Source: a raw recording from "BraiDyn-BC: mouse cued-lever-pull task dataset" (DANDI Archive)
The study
The dataset pairs wide-field cortical calcium imaging with behavioural measurements while water-restricted, head-fixed mice learn, over 15 sessions, to pull a lever with the right forelimb within 1 s of a tone and hold it for water. Mice were also imaged at rest and under anaesthesia.

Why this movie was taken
It is one of many routine sessions, not chosen for what it shows: training day 10, female VGluT1-Cre::Ai162 mouse VG1-GC#119, 168 days old, 57 of 94 trials rewarded. GCaMP6s in excitatory neurons reports population calcium, not single cells, through intact skull. Olfactory bulbs top, visual cortex bottom, left hemisphere left. Left panel: blue-excited fluorescence, fixed contrast. Right panel: blue minus violet dF/F against each pixel's 25th percentile in the clip, -4.4% (black) to +22.9% (white); some blood-flow signal remains on vessels. Each of 199 frames averages 9 raw frames (about 0.3 s), blurring faster events; 0-59.4 s. No spatial scale. Tones with successful pulls: 3.9, 25.9 s; water: 4.0, 26.4 s. Longer pulls: 3.8-7.5, 26.3-29.6, 32.9-35.1 s; many brief uncued pulls between, most with lick-sensor contacts.

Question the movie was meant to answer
How does activity across dorsal cortex relate in time and place to tones, pulls, licking, reward and body movement?

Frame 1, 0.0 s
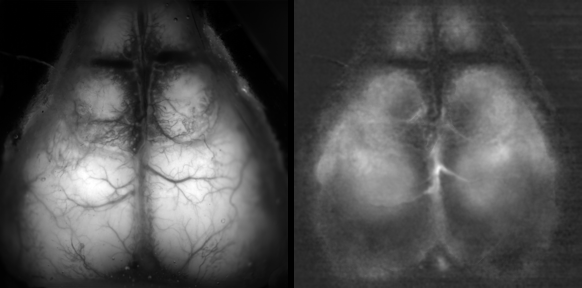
Across the mouse's dorsal cortex, excitatory neurons carry GCaMP6s, so the fluorescence seen through the skull pools calcium from many cell bodies and their processes. The olfactory bulbs lie in front; behind them come frontal motor areas, then somatosensory cortex, with retrosplenial cortex along the midline and visual cortex at the back. Spiking opens voltage-gated calcium channels, and GCaMP6s reports the calcium rise with a slow decay, so closely spaced bursts merge. Sensory input from the thalamus, links between areas and callosal fibres normally couple these regions, and movement often engages them broadly. The experiment asks how this network responds as a thirsty, partly trained mouse hears a tone, pulls with its right forelimb (controlled mainly by left motor cortex) and licks for water.

About four seconds before the first tone, the cortex is already active because the mouse is moving: the sensors record an uncued lever pull with lick contacts at this moment. Frontolateral areas are about 11% and somatosensory areas about 14% above their clip baseline, almost equally in both hemispheres, while visual and much of medial cortex stay lower. This symmetry fits licking and whole-body movement, or arousal, better than a one-sided forelimb command, though a single frame cannot decide. The brightest structures, the midline sinus and its tributary veins, hold no neurons and probably reflect leftover blood signal, brighter when less blood absorbs the light.

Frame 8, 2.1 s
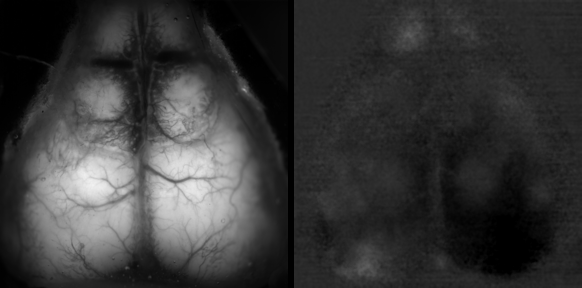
The mouse's cortex goes from broadly active to quiet after the recorded pull ends at 0.5 s and lick contacts stop at 0.3 s. Somatosensory areas of both hemispheres hold or rise slightly until about 0.6 s, most clearly on the right, then dim; left frontolateral cortex dims from the start, and the outer strip on the right fades late. Most of the cortex is near its clip baseline by 2.1 s. A decline over roughly 1.5 s fits excitatory neurons firing less as the movement bout ends, while calcium is cleared and GCaMP6s slowly releases it. Both hemispheres fall together.

The midline sinus and veins fade by 0.6 s, as the lever is released and while the neighbouring cortex is still bright, which supports a vascular origin tied to the movement.

Posterior right cortex, including visual areas, drops well below baseline, starting at its back edge and spreading forward, while a left posterior patch stays slightly raised. The uncorrected fluorescence falls by nearly the same amount, so a one-sided drop in firing, perhaps from loss of visual drive, is more likely than delayed blood flow. The olfactory bulbs, especially the left, stay raised, so the fall is not uniform.

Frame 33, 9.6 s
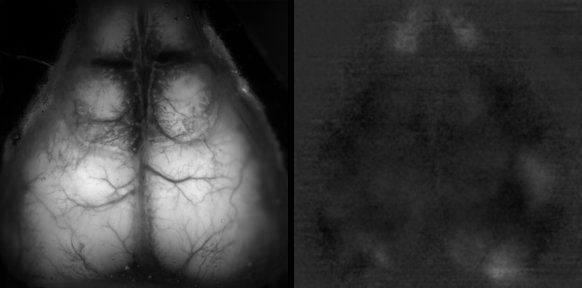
The mouse's cortex switches into a sustained, bilateral active state during the rewarded pull. It is still mostly quiet at 3.3 s, rises from 3.9 s as the mouse pulls (3.8 s), hears the tone and gets water, and by 4.5 s frontolateral and somatosensory neurons in both hemispheres carry raised calcium. Frontolateral signal then sags by about a third by 6.0 s, while medial somatosensory signal, probably from limb areas, climbs slightly through the hold. Medial frontal, retrosplenial and visual areas stay lower. Somatosensory activity remains high at 7.2 s, so continued firing, not just slow GCaMP6s decay, probably sustains it. Holding, licking (4.0–7.3 s), posture and arousal could all contribute; a left motor command alone would not explain the symmetry. Tone, pull and water fall within about 0.2 s, so their effects cannot be separated here.

The midline sinus stays bright for the whole pull and fades within about 0.3 s of release, tying its signal to the movement. After release at 7.5 s, cortical activity falls sharply by 8.4 s, lingering in right somatosensory cortex, and is near baseline by 9.6 s. The olfactory bulbs outlast it, perhaps through sniffing.

Right visual cortex rebounds from its earlier trough to a bright patch at 3.3 s, before the tone, and brightens weakly again at 9.6 s. This favours spontaneous, locally generated fluctuations over a lasting loss of visual drive.

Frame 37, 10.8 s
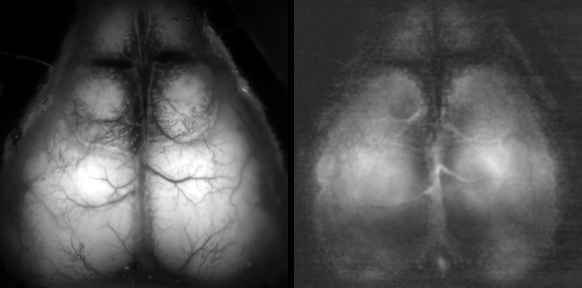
The mouse's cortex enters another bilateral active state, this time with a brief uncued pull (from 10.3 s) and lick contacts (from 10.4 s) but no tone or reward. The same kind of activity therefore accompanies a movement the mouse starts by itself.

Recruitment is staggered. Neurons in right lateral somatosensory cortex, perhaps a whisker or face area, are already slightly active at 9.6 s, about 0.7 s before the lever moves, and their signal grows by 9.9 s and spreads medially by 10.2 s, with weaker left activity. An earlier face or body movement, or preparation, could explain this. Both hemispheres then rise steeply in the frame after the pull begins, and by 10.8 s somatosensory cortex is strongest, about 16% above baseline on both sides. A right somatosensory patch lags, staying dim at 10.5 s before filling in. A round medial frontal patch on the left remains lower, so recruitment is not uniform. Right visual activity precedes the surge, then fades into its surroundings.

The sinus and veins brighten by 10.5 s, with the pull. That is too fast for dilation driven by neural activity, and brightening means less absorbing blood; in other mice, locomotion onset quickly lowers blood content in large draining veins (PMC11931294).

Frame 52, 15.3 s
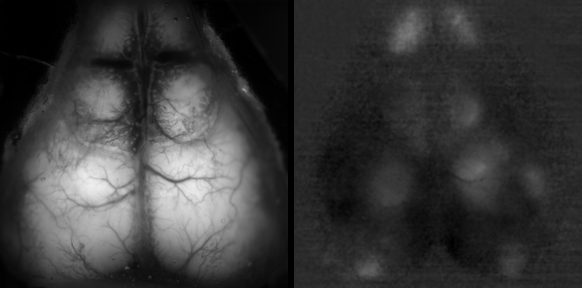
The mouse's cortex runs through two separate active bouts, each with a short uncued pull and licking but no tone or reward. The first peaks in somatosensory cortex of both hemispheres at 11.4 s, just after the lever is released at 11.3 s, then falls by 12.3 s and nears baseline by 13.2 s. A second starts with the next pull (13.3–13.9 s) and becomes stronger on the right by 14.4 s, after release. By 15.3 s it has shrunk to islands in somatosensory, right medial frontal and posterior visual cortex. Activity follows self-initiated movement, but the late right bias argues against a purely right-forelimb command.

The sinus and veins brighten at each pull and fade at release while neurons remain active, and some veins are dark by 14.4 s. Dilation driven by neural activity should lag and outlast it, so a movement-related loss of venous blood is likelier.

The olfactory bulbs are brightest at 12.0–12.3 s and again at 14.7 s, each time about 0.6 s after the somatosensory peak, and remain raised at 15.3 s, perhaps reflecting sniffing. Right visual cortex also brightens at 12.3 s, then dips, so its activity is partly independent of the bouts.

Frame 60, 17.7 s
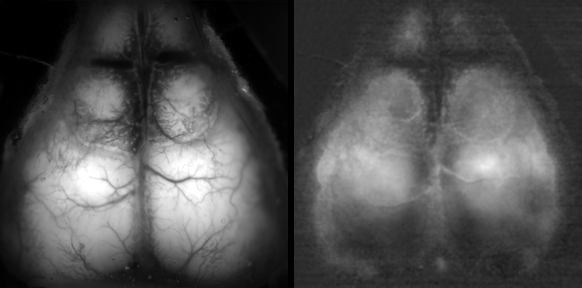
The mouse's cortex sinks into a deep bilateral trough, then switches abruptly into another active bout as the mouse makes an uncued pull (from 17.0 s) and licks (from 17.2 s). The remaining somatosensory islands fade by 16.2 s, while posterior visual activity, strongest on the left, spreads forward before collapsing by 16.5 s. By 16.8 s lateral and visual cortex lie well below baseline, but medial frontal cortex stays closer to it. A shared pause in firing while the mouse is between movements could explain this; extra blood absorption after the earlier bouts may deepen it, mainly in visual cortex.

By 17.4 s frontal and somatosensory neurons in both hemispheres are active, and somatosensory signal is still climbing at 17.7 s, similar on the two sides with its brightest focus on the right. Visual cortex lags and the round left medial frontal patch again stays lower. A hair outside the brain appears in the difference signal with the onset, agreeing with the recorded movement, and the venous flash starts in the same frame as the pull.

The olfactory bulbs, mostly the left, brighten during the trough and dim at onset, so they are not simply following the cortex.

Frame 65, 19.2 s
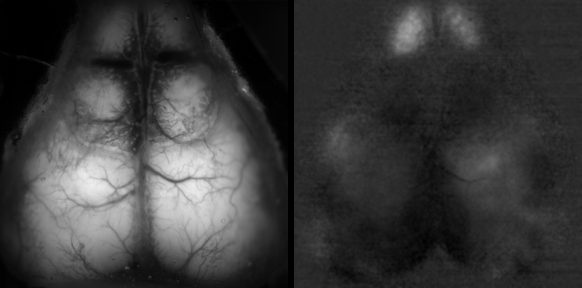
The mouse's cortex ends this bout quickly once the lever is released at 17.9 s and licking stops, after peaking at 18.0 s in somatosensory cortex of both hemispheres. Frontal areas are near or below baseline by 19.2 s, while right medial somatosensory cortex and a left lateral patch hold a weak remnant. Frontal and forelimb-level somatosensory signals lose half their peak at nearly the same time (about 18.6 s), so the frontal area looks quieter sooner mainly because it started from a lower peak. Medial somatosensory neurons, probably in limb areas, trail by only about 0.2 s, most clearly on the right, which weakly suggests that sensory feedback outlasts the movement. A right-hemisphere band reaches backward and sideways from somatosensory cortex at 18.6–18.9 s and posterior right visual cortex brightens slightly, so the retreat is uneven.

The large right vein flips from bright to dark by 18.0 s, with lever release and while neurons are at their peak, again too early for slow dilation; blood returning to the vein as the movement ends fits better.

Both olfactory bulbs brighten strongly from 18.3 s as cortex falls, peak at 18.9 s and dim by about a third by 19.2 s. This lag probably reflects mitral and tufted cells driven by sniffing, although breathing is not visible and residual blood signal could contribute.

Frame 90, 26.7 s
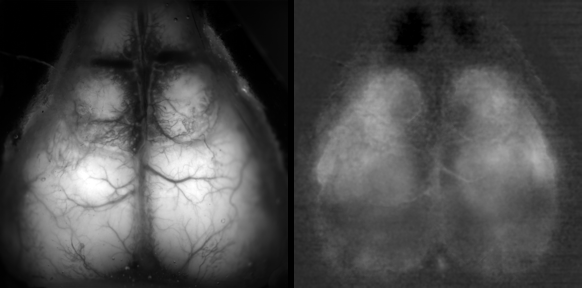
The mouse's cortex alternates between two opposed states, and the second rewarded pull falls at one of these switches. At 19.8–20.1 s visual cortex is bright while frontal and somatosensory areas lie below baseline; by 21.0 s visual cortex is in trough too. An uncued pull with licks (21.4–21.9 s) brings a frontal and somatosensory bout that outlasts release by about a second. By 24.3 s these areas are in their deepest trough yet, leaving a bright right visual patch.

By 25.5 s, just before the tone at 25.9 s, visual and retrosplenial neurons are active in both hemispheres, so sound cannot have triggered this. Two round patches of medial somatosensory cortex, probably limb areas, stay low. At 26.1 s, 0.2–0.5 s after tone onset, frontal and somatosensory areas are still near or below baseline; they rise at 26.4 s with pull, water and licking. The tone alone therefore evokes no broad response here. At 26.7 s frontal and somatosensory neurons are active on both sides and posterior activity is weaker. Competing networks, or movement and arousal drive, could explain the alternation; residual blood signal may deepen the troughs.

The olfactory bulbs peak at 23.1–23.4 s as the uncued bout fades, but are far below baseline before and into the pull, so their link to movement is variable.

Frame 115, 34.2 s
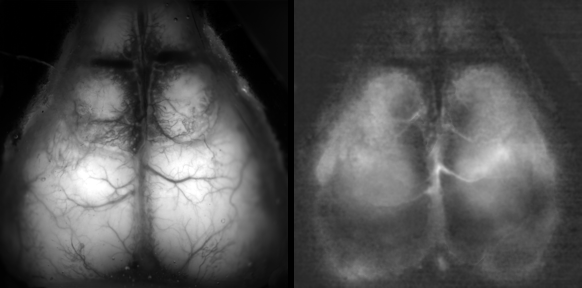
The mouse's cortex holds its bilateral active state through the rewarded pull, shuts down after release, then re-enters a similar state during an uncued pull. Frontal and somatosensory neurons remain active at 27.9 and 29.1 s, with paired somatosensory foci of similar strength; continued firing from limb or posture feedback probably sustains them. Somatosensory signal surges to about 22% at 29.7 s, as the lever is released and licking stops, perhaps with a postural adjustment. It then falls, and medial somatosensory neurons, probably in limb areas, are back near baseline by 31.5 s. Frontolateral cortex and the lateral somatosensory strips hold 4–6% at 31.5 s, so here the frontal signal outlasts the limb signal. Mouth or whisker movement without sensor contact could sustain it. By 31.8 s visual cortex, mainly the right, is below baseline.

The next pull begins at 32.9 s with licks from 33.2 s, and by 34.2 s frontal and somatosensory areas are again active on both sides, so neither tone nor its water reward is needed for this state. Movement, licking and arousal remain candidates.

The sinus and veins brighten again at 33.0 s with the pull, favouring a movement-related origin. The olfactory bulbs peak after release, at 30.6–30.9 s, repeating their earlier lag.

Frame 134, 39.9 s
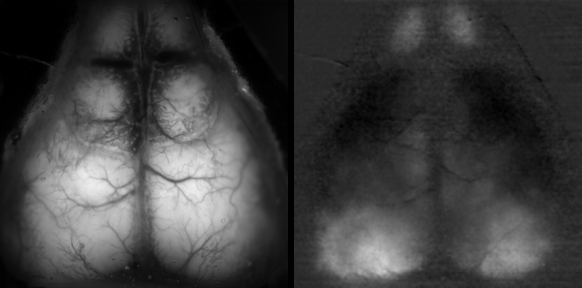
The mouse's cortex ends the uncued pull, rests briefly, then passes through another bout whose activity shifts from front to back. By 36.3 s, after release at 35.1 s, the remaining signal lies mainly in paired medial somatosensory foci, probably limb areas. At 36.6 s retrosplenial neurons brighten along the midline to about 6% while somatosensory and frontal cortex are near baseline, and they stay raised as the next pull begins at 37.1 s. This midline activity comes before the movement and could be preparation or rising arousal.

By 38.1 s, after that pull and its licks, frontal and somatosensory neurons are active on both sides, and limb areas reach about 20%. The left focus now matches the right. Visual cortex and a left lateral posterior band join by 39.0 s as frontal signal weakens. By 39.9 s only visual areas stay strongly raised, and frontolateral cortex is far below baseline. Visual feedback or a switch to a competing posterior network could explain this. Frontal signal falls at much the same pace as after other bouts, and uncorrected fluorescence falls equally, so the trough mainly suggests that frontal firing has dropped.

The olfactory bulbs brighten at 36.0 and 39.0 s as frontal activity declines, repeating their lag.

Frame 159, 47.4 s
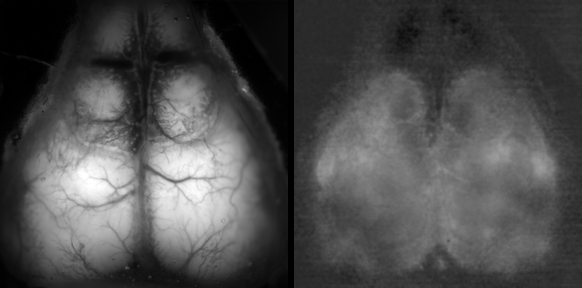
The mouse's cortex enters three active bouts, each with an uncued pull. At 41.1 s, and again at 46.2–46.8 s, medial frontal and retrosplenial cortex are raised just before a pull while paired medial somatosensory patches, probably limb areas, stay low, much as before the second tone. This could be preparation or rising arousal.

By 42.3 s, after the pull at 41.2–41.9 s with licks, limb and forelimb-level somatosensory areas are strong on both sides and frontal cortex has joined. Most of the cortex is near baseline again by 43.2 s. A very short pull at 43.5–43.8 s without any lick contact then re-activates it: somatosensory neurons reach about 12% at 44.1 s, but frontolateral and lateral somatosensory cortex reach only 6–7%, less than in bouts with licking. That fits mouth-related areas being less engaged. The sinus and veins flash with this pull at 43.8 s and with the next at 47.1 s. By 45.0 s most areas are near or below baseline.

The state at 47.4 s follows a pull from 46.9 s with licks. Visual and retrosplenial neurons take part, lateral somatosensory strips are strong, and round medial frontal patches stay lower on both sides.

The olfactory bulbs are raised alongside cortex at 42.3 s and deeply depressed at 46.2 s, so their lag behind cortex is not consistent.

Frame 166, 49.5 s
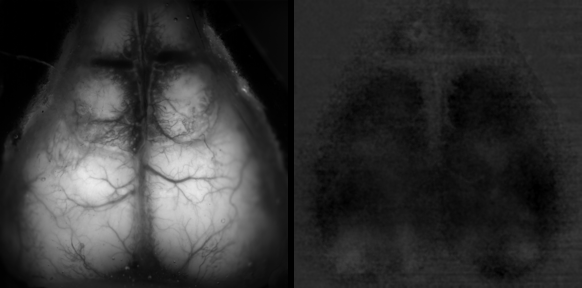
The mouse's cortex completes this bout, which accompanies an uncued pull (46.9–47.7 s) and licks, then falls into a nearly global trough. Lateral somatosensory strips, probably face or mouth areas, are already near their peak at 47.7 s, as the last lick contact is recorded. More medial somatosensory neurons, probably in limb areas, peak at 48.0 s on both sides, and the forelimb-level patch is clearly stronger on the left (about 19% against 15%). That left bias fits the recorded right-forelimb pull added to bilateral orofacial movement, although other bouts lack it.

Frontal, lateral and somatosensory signals halve within about 0.2 s of one another, with medial somatosensory foci last; these and left visual cortex still stand out at 48.6 s, consistent with lingering sensory feedback. By 49.5 s almost the whole cortex is below baseline, with only weak posterior visual patches. Firing has probably dropped broadly; delayed blood absorption after the bout may deepen the trough. The frontal midline stays nearer baseline, probably because the sinus lacks neurons.

The olfactory bulbs peak around 48.3–48.6 s as cortex declines, so their lag returns in this bout.

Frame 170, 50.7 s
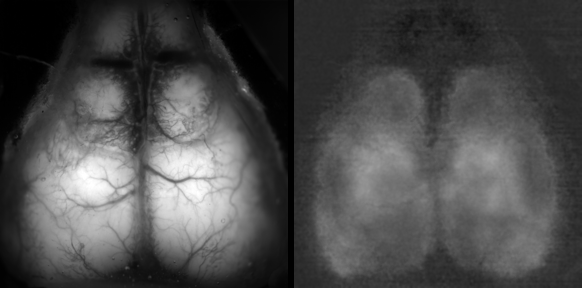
The mouse's cortex climbs out of its trough in a staged sequence, recruiting medial and posterior networks before the limb areas and before the lever moves. Posterior visual patches brighten on both sides by 49.8 s. By 50.1 s, medial frontal, retrosplenial and lateral posterior neurons are active together, while paired medial somatosensory patches, probably limb areas, stay dark. The uncued pull starts only at 50.6 s. The limb patches fill in around that time, and somatosensory cortex leads on both sides at 50.7 s. Retrosplenial and cingulate areas are counted as nodes of a default-mode network (PMC9931216); here a midline network of that kind may give way to movement and its sensory feedback, or rising arousal may recruit areas in turn.

The medial frontal signal flanks a darker sinus, so at this onset it is probably neural. The sinus shows no strong flash, suggesting a gentler movement, and no lick contact is recorded with this pull.

The olfactory bulbs are deeply depressed from 49.8 to 50.4 s, then partly recover, perhaps through a change in sniffing.

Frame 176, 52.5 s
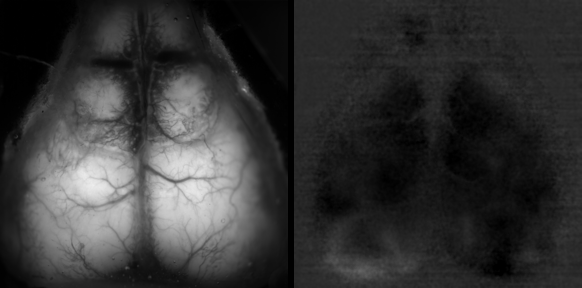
The mouse's cortex completes this uncued bout and drops into another nearly global trough after the lever is released at 51.4 s. Somatosensory neurons on both sides peak at 51.0–51.3 s, joined by bands running backward and sideways toward parietal and perhaps auditory cortex, and by visual cortex. An oval lateral area in each hemisphere stays lower, and the lateral strips and frontolateral cortex reach only about 6%. No lick contact was recorded with this pull. The 47.7 s bout, with licking, drove the lateral strips to about 16% while limb areas were similar in both bouts, so the strips probably serve the mouth and the more medial patches the limbs.

Frontal and somatosensory signals halve together at about 51.8 s; frontal neurons reach baseline first because their peak was smaller, while weak somatosensory and left posterior visual activity remains at 51.9 s. By 52.2 s right posterior visual cortex is below baseline while its left counterpart stays raised, so the visual areas shut down unequally. By 52.5 s only a faint left visual remnant persists; falling spiking and delayed blood absorption could together explain the trough.

The olfactory bulbs rebound from depression at 50.7 s to a peak at 51.6 s as cortex declines, then fade, again probably reflecting sniffing.

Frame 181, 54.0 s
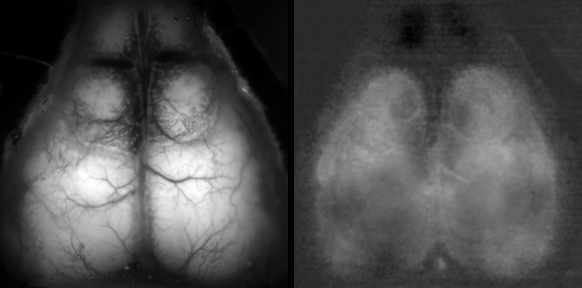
The mouse's cortex leaves its trough from front and back, then enters another broad bilateral active state with an uncued pull (from 53.6 s) and licks (from 53.9 s). Retrosplenial and medial visual neurons stir first, at 52.8 s, about 0.8 s before the lever moves. By 53.1 s paired frontal and posterolateral visual areas have joined them while somatosensory cortex stays deeply depressed. Medial somatosensory patches, probably limb areas, are among the last to recover, repeating the order seen at 50.1 s. In other mouse studies premotor neurons of anterolateral motor cortex, a mouth field, change firing before licks (PMC10255067), so the early frontal firing could prepare the movement, with sensory feedback recruiting the rest. Rising arousal is an alternative.

The steep rise comes at 53.7–54.0 s, just after the pull begins. Veins brighten at 53.7 s, before cortex is strongest, again with the movement. By 54.0 s, with licking under way, frontolateral and lateral somatosensory neurons are ahead of the medial limb patches, and round medial frontal patches stay lower on both sides.

A left medial visual patch is in trough by 53.7 s, then recovers; delayed blood absorption may contribute. The olfactory bulbs are most depressed around 53.4 s, just before the surge, as in the previous bout.

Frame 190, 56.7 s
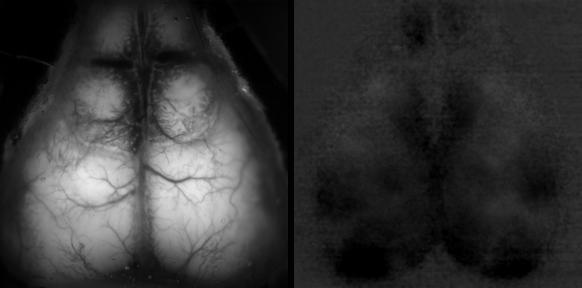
The mouse's cortex drives this bout to a strong somatosensory peak, then shuts down from front to back. The main pull ends at 54.4 s and the last lick contact is at 54.2 s, but two very brief lever movements follow at 54.9 and 55.3 s. Frontolateral and lateral somatosensory cortex peak at 54.6 s and then decline, while medial somatosensory neurons, probably in limb areas, keep climbing to a peak at 55.2 s, strongest on the right. That split fits mouth-related areas following licking and limb areas following continued forelimb or postural movement. Tissue edges outside the cortex appear in the difference signal, supporting movement.

Right somatosensory activity extends backward and sideways by 55.2 s while frontal signal fades. Frontal cortex loses half its peak about 0.4 s before somatosensory cortex, a clearer gap than in earlier bouts, and at 55.8 s somatosensory and posterolateral visual neurons remain active, perhaps through continuing sensory feedback. By 56.4 s most of the cortex is near or below baseline, and by 56.7 s visual areas are the deepest trough. The somatosensory fall is about as fast as after several earlier bouts, as expected if firing simply stops and GCaMP6s clears; blood absorption may deepen the visual trough.

The olfactory bulbs swing from depressed at 54.0 s to bright at 55.2–55.8 s, then below baseline, again lagging frontal cortex.

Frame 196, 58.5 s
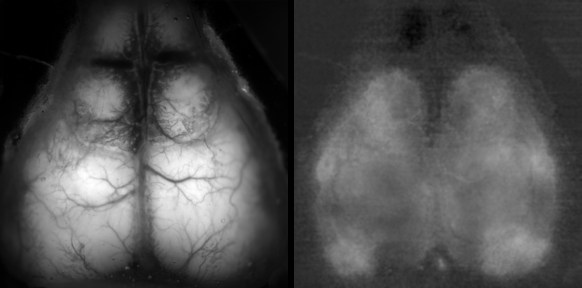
The mouse's cortex recovers from its trough in the same staged order as before the last two pulls, again ahead of an uncued pull (58.1 s) with licks (from 58.3 s), so this looks like a recurring route into movement. Visual and lateral cortex sink further at 57.0 s, then posterolateral visual neurons brighten on both sides by 57.6 s, half a second before the lever moves. Retrosplenial and medial frontal neurons join by 57.9 s, flanking a dark sinus, while the paired medial somatosensory patches, probably limb areas, stay depressed. Most of the cortex rises together at 58.2 s, just after the pull begins. By 58.5 s frontolateral, lateral somatosensory and visual areas lead, and the retrosplenial signal no longer stands out.

Rising arousal or internal preparation could recruit the midline and posterior areas first, with movement and its feedback following. A left medial visual patch stays dark until 58.2 s, so local inhibition or delayed blood absorption may hold back some areas.

The olfactory bulbs are most depressed around 57.3–57.9 s, just before the surge, and then partly recover, as in the previous two bouts.

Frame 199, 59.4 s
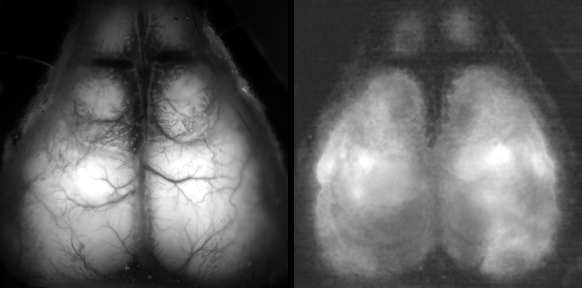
The mouse's cortex carries this bout into strong somatosensory activity, still building on both sides when the clip ends, just after the uncued pull (58.1–59.2 s) and its licks (58.3–59.1 s). A right lateral somatosensory focus emerges by 58.8 s. By 59.1 s it is bright and two smaller left foci have appeared, while the medial patches, probably limb areas, fill in behind frontolateral cortex. This completes the staged order again and fits movement and its sensory feedback following earlier midline and posterior activity. Lateral somatosensory strips reach about 19%, their strongest in the clip, in keeping with the licking. Sharp patch borders run along large veins, so absorption by blood may shape them.

Recruitment stays selective: the round medial frontal patches and medial posterior cortex remain lower, and right visual cortex stays active while the left becomes less distinct. Frontolateral signal has already stopped rising at 59.4 s. The right vein brightens faintly at 58.8 s and fades by 59.4 s, after release, again too early for slow dilation.

The olfactory bulbs swing from depressed to raised as cortex rises, so their peak need not await cortical decline; sniffing probably changes with the bout.

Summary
Excitatory neurons across the mouse's dorsal cortex are coupled by thalamic, cortical and callosal connections, and GCaMP6s reports their pooled calcium. In this minute the cortex alternates between broad bilateral active states and troughs, and every broad bout accompanies a recorded lever pull, cued or not. It is active during the pull at 0 s, quiet by 2.1 s, then active through the first rewarded pull, with a sharp fall after release. Short uncued pulls bring bouts peaking near 11.4 and 18.0 s. Visual and retrosplenial activity at 25.5 s gives way to frontal and somatosensory activity during the second rewarded pull, and a similar state accompanies the longer uncued pull at 34.2 s. Visual cortex alone stays strongly active at 39.9 s. From about 47 s, pulls recur every 3–4.5 s, separated by near-global troughs (49.5, 52.5, 56.7 s). The last bout is still building at 59.4 s. The midline sinus brightens with pulls and usually fades at release, probably because large veins hold less blood during movement; residual blood absorption may deepen some troughs.

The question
The movie answers this partly. All 14 pulls after the first second are followed by bilateral frontal and somatosensory activity, mostly rising steeply within about 0.3 s of lever onset. Only two were cued, so neither tone nor reward is required. In the first trial tone, pull and water cannot be separated; in the second, frontal and somatosensory areas are still near baseline 0.2–0.5 s after tone onset and rise only with the pull. Licking matters by area: in the two pulls without lick contacts (43.5, 50.6 s) lateral somatosensory and frontolateral cortex reach only about 6–7% and 6%, against 11–19% and 8–15% with licking, while medial somatosensory cortex, probably limb areas, is unchanged. A resting session of the same mouse agrees: long lick-free pulling raised medial far more than frontolateral signal, and a lick without a pull still brought a broad bout. The left bias expected of a right-forelimb command is mostly absent (an exception is 48.0 s). After release, frontal and somatosensory signals usually fall together; frontal falls clearly first at 55.5 s but outlasts limb areas at 31 s. Body movement was recorded only coarsely, so its separate contribution remains open.

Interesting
1. Retrosplenial cortex rises while medial somatosensory areas stay low before seven of the last nine pulls (from 25.5 s: 36.6, 41.1, 46.2, 50.1, 53.1, 57.9 s), often with posterior visual or medial frontal areas, but not clearly before earlier pulls. This could be preparation or rising arousal; elsewhere, cortical activity predicts self-initiated pulls seconds ahead (PMC9671502). I am fairly sure of the order, less of its meaning. Aligning all sessions to pull onset, with pupil size and video, would test it.

2. The olfactory bulbs usually brighten about 0.6 s after somatosensory cortex (12.0, 18.9, 51.6 s) and dim before late pulls, but not always (16.8, 59.4 s). Sniffing tied to bouts could explain this; confidence is low to moderate. Recording breathing, with a calcium-independent fluorophore as control, would test it.

3. Visual cortex can be active while frontal cortex is in trough (20.1, 39.9 s), and its two sides can diverge (2.1, 52.2 s) far more than frontal or somatosensory areas do. This may reflect competing networks or local fluctuations. The pattern is clear and also present in the uncorrected fluorescence, but its cause is open. Imaging in darkness, with separate haemoglobin measurement, would help decide.

